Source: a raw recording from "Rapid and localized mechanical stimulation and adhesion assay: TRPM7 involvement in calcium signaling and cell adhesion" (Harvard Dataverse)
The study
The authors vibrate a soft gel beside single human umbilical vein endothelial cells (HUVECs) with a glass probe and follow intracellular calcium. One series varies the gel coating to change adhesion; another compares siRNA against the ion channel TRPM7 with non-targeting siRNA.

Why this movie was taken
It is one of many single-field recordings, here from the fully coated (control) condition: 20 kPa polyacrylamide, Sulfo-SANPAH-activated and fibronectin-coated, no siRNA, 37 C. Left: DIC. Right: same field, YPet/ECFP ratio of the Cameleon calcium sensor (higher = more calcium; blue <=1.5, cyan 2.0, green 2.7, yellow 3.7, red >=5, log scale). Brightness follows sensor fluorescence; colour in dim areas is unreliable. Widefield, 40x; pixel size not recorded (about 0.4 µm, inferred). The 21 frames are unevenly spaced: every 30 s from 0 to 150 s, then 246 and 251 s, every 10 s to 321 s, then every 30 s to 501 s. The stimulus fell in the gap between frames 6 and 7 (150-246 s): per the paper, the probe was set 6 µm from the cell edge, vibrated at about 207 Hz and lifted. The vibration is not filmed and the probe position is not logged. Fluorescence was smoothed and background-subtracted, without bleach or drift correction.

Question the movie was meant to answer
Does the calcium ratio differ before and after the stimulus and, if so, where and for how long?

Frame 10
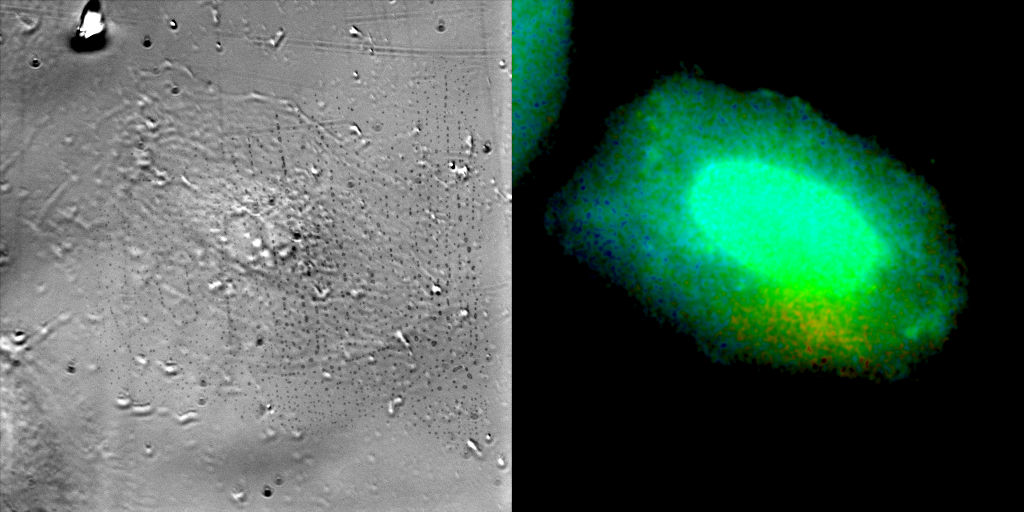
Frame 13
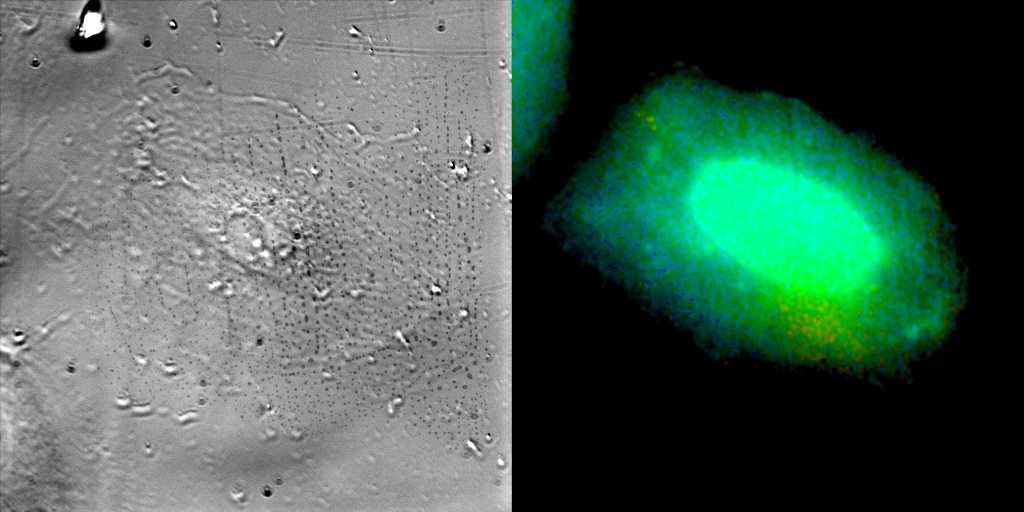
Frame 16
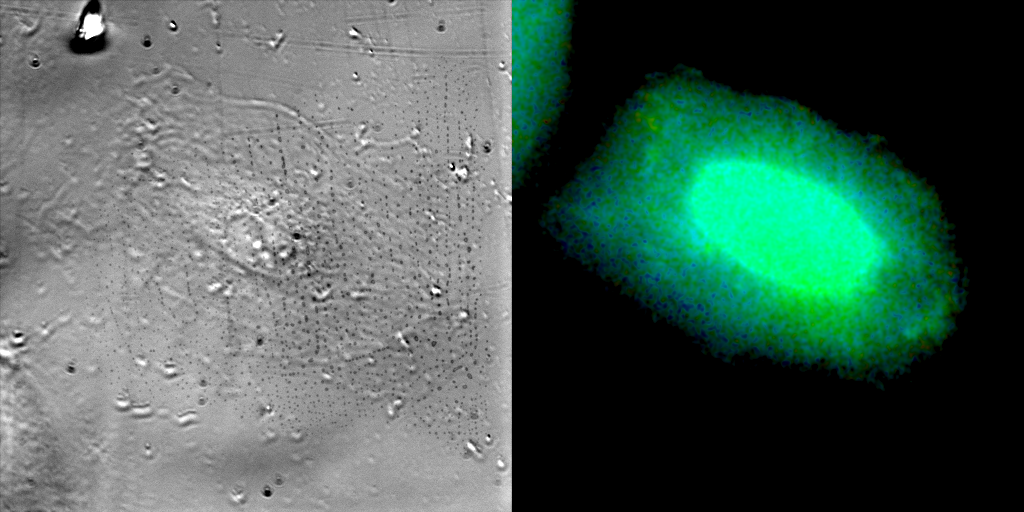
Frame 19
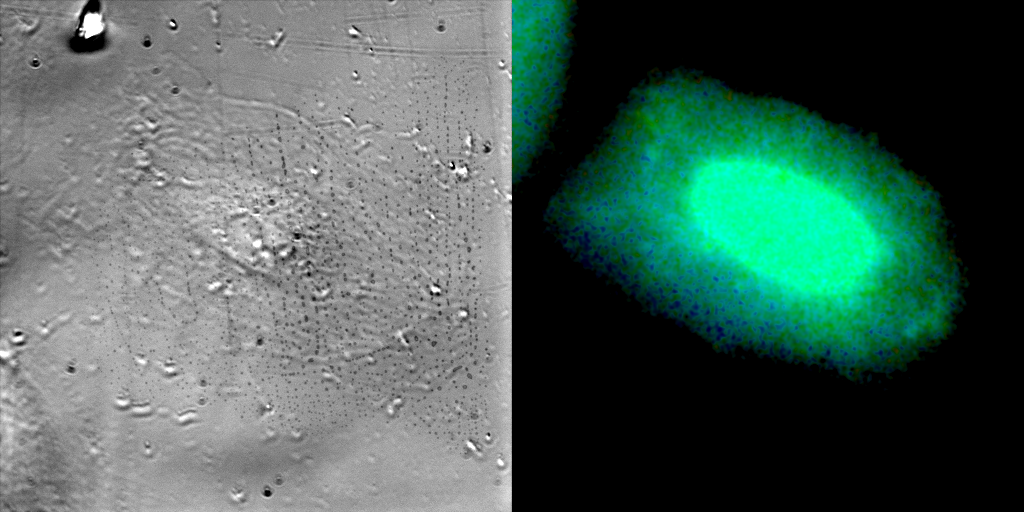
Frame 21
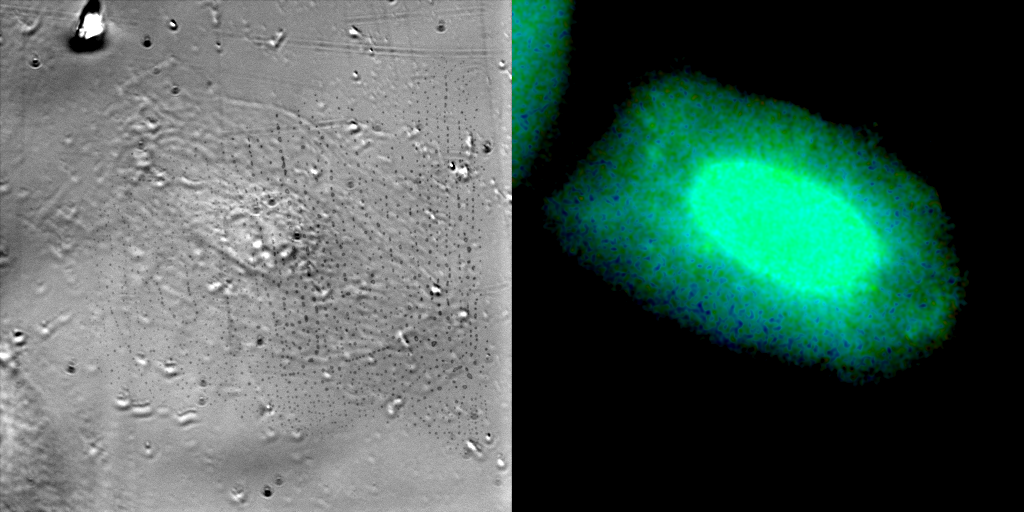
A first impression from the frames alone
Delayed, isolated second calcium rise at a pole the first rise never reached. Seen in frames: at 381 s on the stated schedule (labelled 401 s) this corner is strongly raised, with a gradient into the oval's near end. It is at baseline in the frames before (351 s) and after (411 s). By then the first patch has nearly gone, and no front links the two sites. Known: mechanical calcium responses usually start at the strained side, and a delayed wave would normally cross the cytoplasm between. Inference: a separate entry or release site fired about 135 s after filming resumed, when the probe had reportedly been lifted. Candidates are traction-gated channels, delayed IP3-receptor release and spontaneous activity. It was sampled once.

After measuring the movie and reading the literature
Late second calcium burst at cell's far end
In two of six blood-vessel cells examined, after one side answered a nearby vibration with a calcium rise, a separate burst appeared at the opposite end with no crossing wave caught on film; whether the vibration caused it could not be tested.

Cause first: it is untested. There is no sham recording, drug, traction measurement or fast sampling of this event. The available comparison does not show that the stimulus matters: 2 large far-pole events in 72 post-stimulus frames against 0 in 31 pre-stimulus frames from six cells, a split expected by chance about half the time (arithmetic on).

What is seen is firm. A vibrating probe beside an endothelial cell should raise calcium where the gel is strained, and the lower side was high when filming resumed, then decayed. At 381 s the opposite corner reads 3.18, against 2.32 +/- 0.03 in the other 20 frames, with baseline values 30 s before and after. The rise covers 14% of the cell, falls off smoothly from the corner and lifts only the near end of the sensor-bright oval. The path between is low and the neighbour's visible part flat. Registration, smoothing and brightness do not explain it, but 30 s sampling could hide a quick crossing front.

It recurs in 1 of 5 other movies, so in 2 of 6 cells. In NORMAL-D1-C6 the far pole reaches 3.27 at 235 s while mid-cell points are 1.94-2.09. Two measurements temper this. The mid-cell had already crept up by 5-6%, and the first site rose again at 245 s. The same pole was slightly raised in one frame before any stimulus, and again at 345 s, which suggests, in that one cell, that a pole can be active by itself. One coated cell re-fired at its first site, one responded locally, one uncoated cell had a weak simultaneous second region, and one did nothing.

My reading, at about 50%, is that an excitable edge fired its own event. Delayed IP3 or ER release is a close rival: the group's earlier paper ties distant calcium here to PLC, stores and actomyosin, and a stem-cell study finds ER delays near 100 s. In this movie a tip-like object also arrives by 261 s, about 20 µm from the corner. It moves with the gel and nothing local shifts, but brief contact is possible. Traction-gated channels, one of the first reader's candidates, are untested.

The source paper measures one circle near the probe and would not count this event; the passages read do not mention one. The nearest opened paper, PMC3203865, sorts responses into global and local. What is left as new is a far-pole event separate in time, in two cells. Peripheral flickers and front pulses are known, so this is a new case of a known kind.

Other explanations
1. Stimulus-triggered delayed release (diffusing IP3, or force reaching the ER late), about 28%. For: both large events are post-stimulus; distant responses in this preparation need PLC, ER stores and actomyosin; ER release after laser-tweezer traction in stem cells lags by about 100 s; the C6 mid-cell creep. Against: the frame counts do not show stimulus dependence, and latency differs (under 20 s after filming resumed in C6, over 100 s here). 
2. Unlogged mechanical disturbance at the NW corner, about 12%. For: the new object about 20 µm from this corner, which may be debris or the probe tip. Against: it was present 120 s earlier, moves with the gel (0.82 px; NW beads 0.90 px, frames 16-17), with no local displacement at frame 17; no new object in C6. Brief contact in the 30 s gap is not excluded. 
3. A fast wave from the first site missed between frames, about 6%. For: 30 s sampling. Against: the first patch was shrinking; in C6 the far pole is high before the middle. 
4. Signal from the neighbour, about 3%: its visible part is flat, gap about 44 px, but most of it is outside the field. 
5. Optical or display artefact, about 1%.

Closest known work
Nearest, opened: PMC3203865 (Results read): same group, HUVEC, Cameleon and gel vibration; responses classed global (80%) or local (20%) by near against far thirds; distant calcium ascribed to PLC/IP3/ER release and dependent on actomyosin. Left as new: a large far-pole event separate in time from the first, with the middle low in the sampled frames, in 2 of 6 cells. 
PMC4337650 (opened, passages): laser-tweezer force on stem cells; ER release delayed about 100 s. Differs: cell type, stimulus, no separate far pole in the passages read. 
PMC6685976 (opened, passages): myosin-driven Piezo1 flickers without external force, richer at the periphery. Differs: local flickers, whereas this event covers 14% of the cell. 
PMC4421034 (opened, passages): review of local calcium pulses at the front of migrating cells, including endothelial leader cells. 
PMC3531288 (abstract only): mechanically started waves along chains of endothelial cells. 
From memory only, not found by search: endothelial waves starting at caveolin-rich edges.

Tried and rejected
Stage or focus jump: the 16 -> 17 shift is smaller than harmless pre-stimulus shifts. Spill-over from the first patch: the corner was at baseline through frame 16 and the path between is low. Neighbour-driven: its visible part is flat. New object pressing the gel at frame 17: no local displacement. Stimulus dependence by pre/post counts: not shown (2 in 72 against 0 in 31 frames). The frame 17 label '401 s' in the contact sheets is wrong on the logged schedule; 381 s is used. Slight NW rises in frames 3 and 11 (2.37, 2.38) are about 2 SD and were not counted. A weak pre-stimulus rise at the dim SE edge in frames 5-6 (+0.16-0.17 log2) was not counted because colour there is unreliable; if real, it would favour spontaneous edge activity.

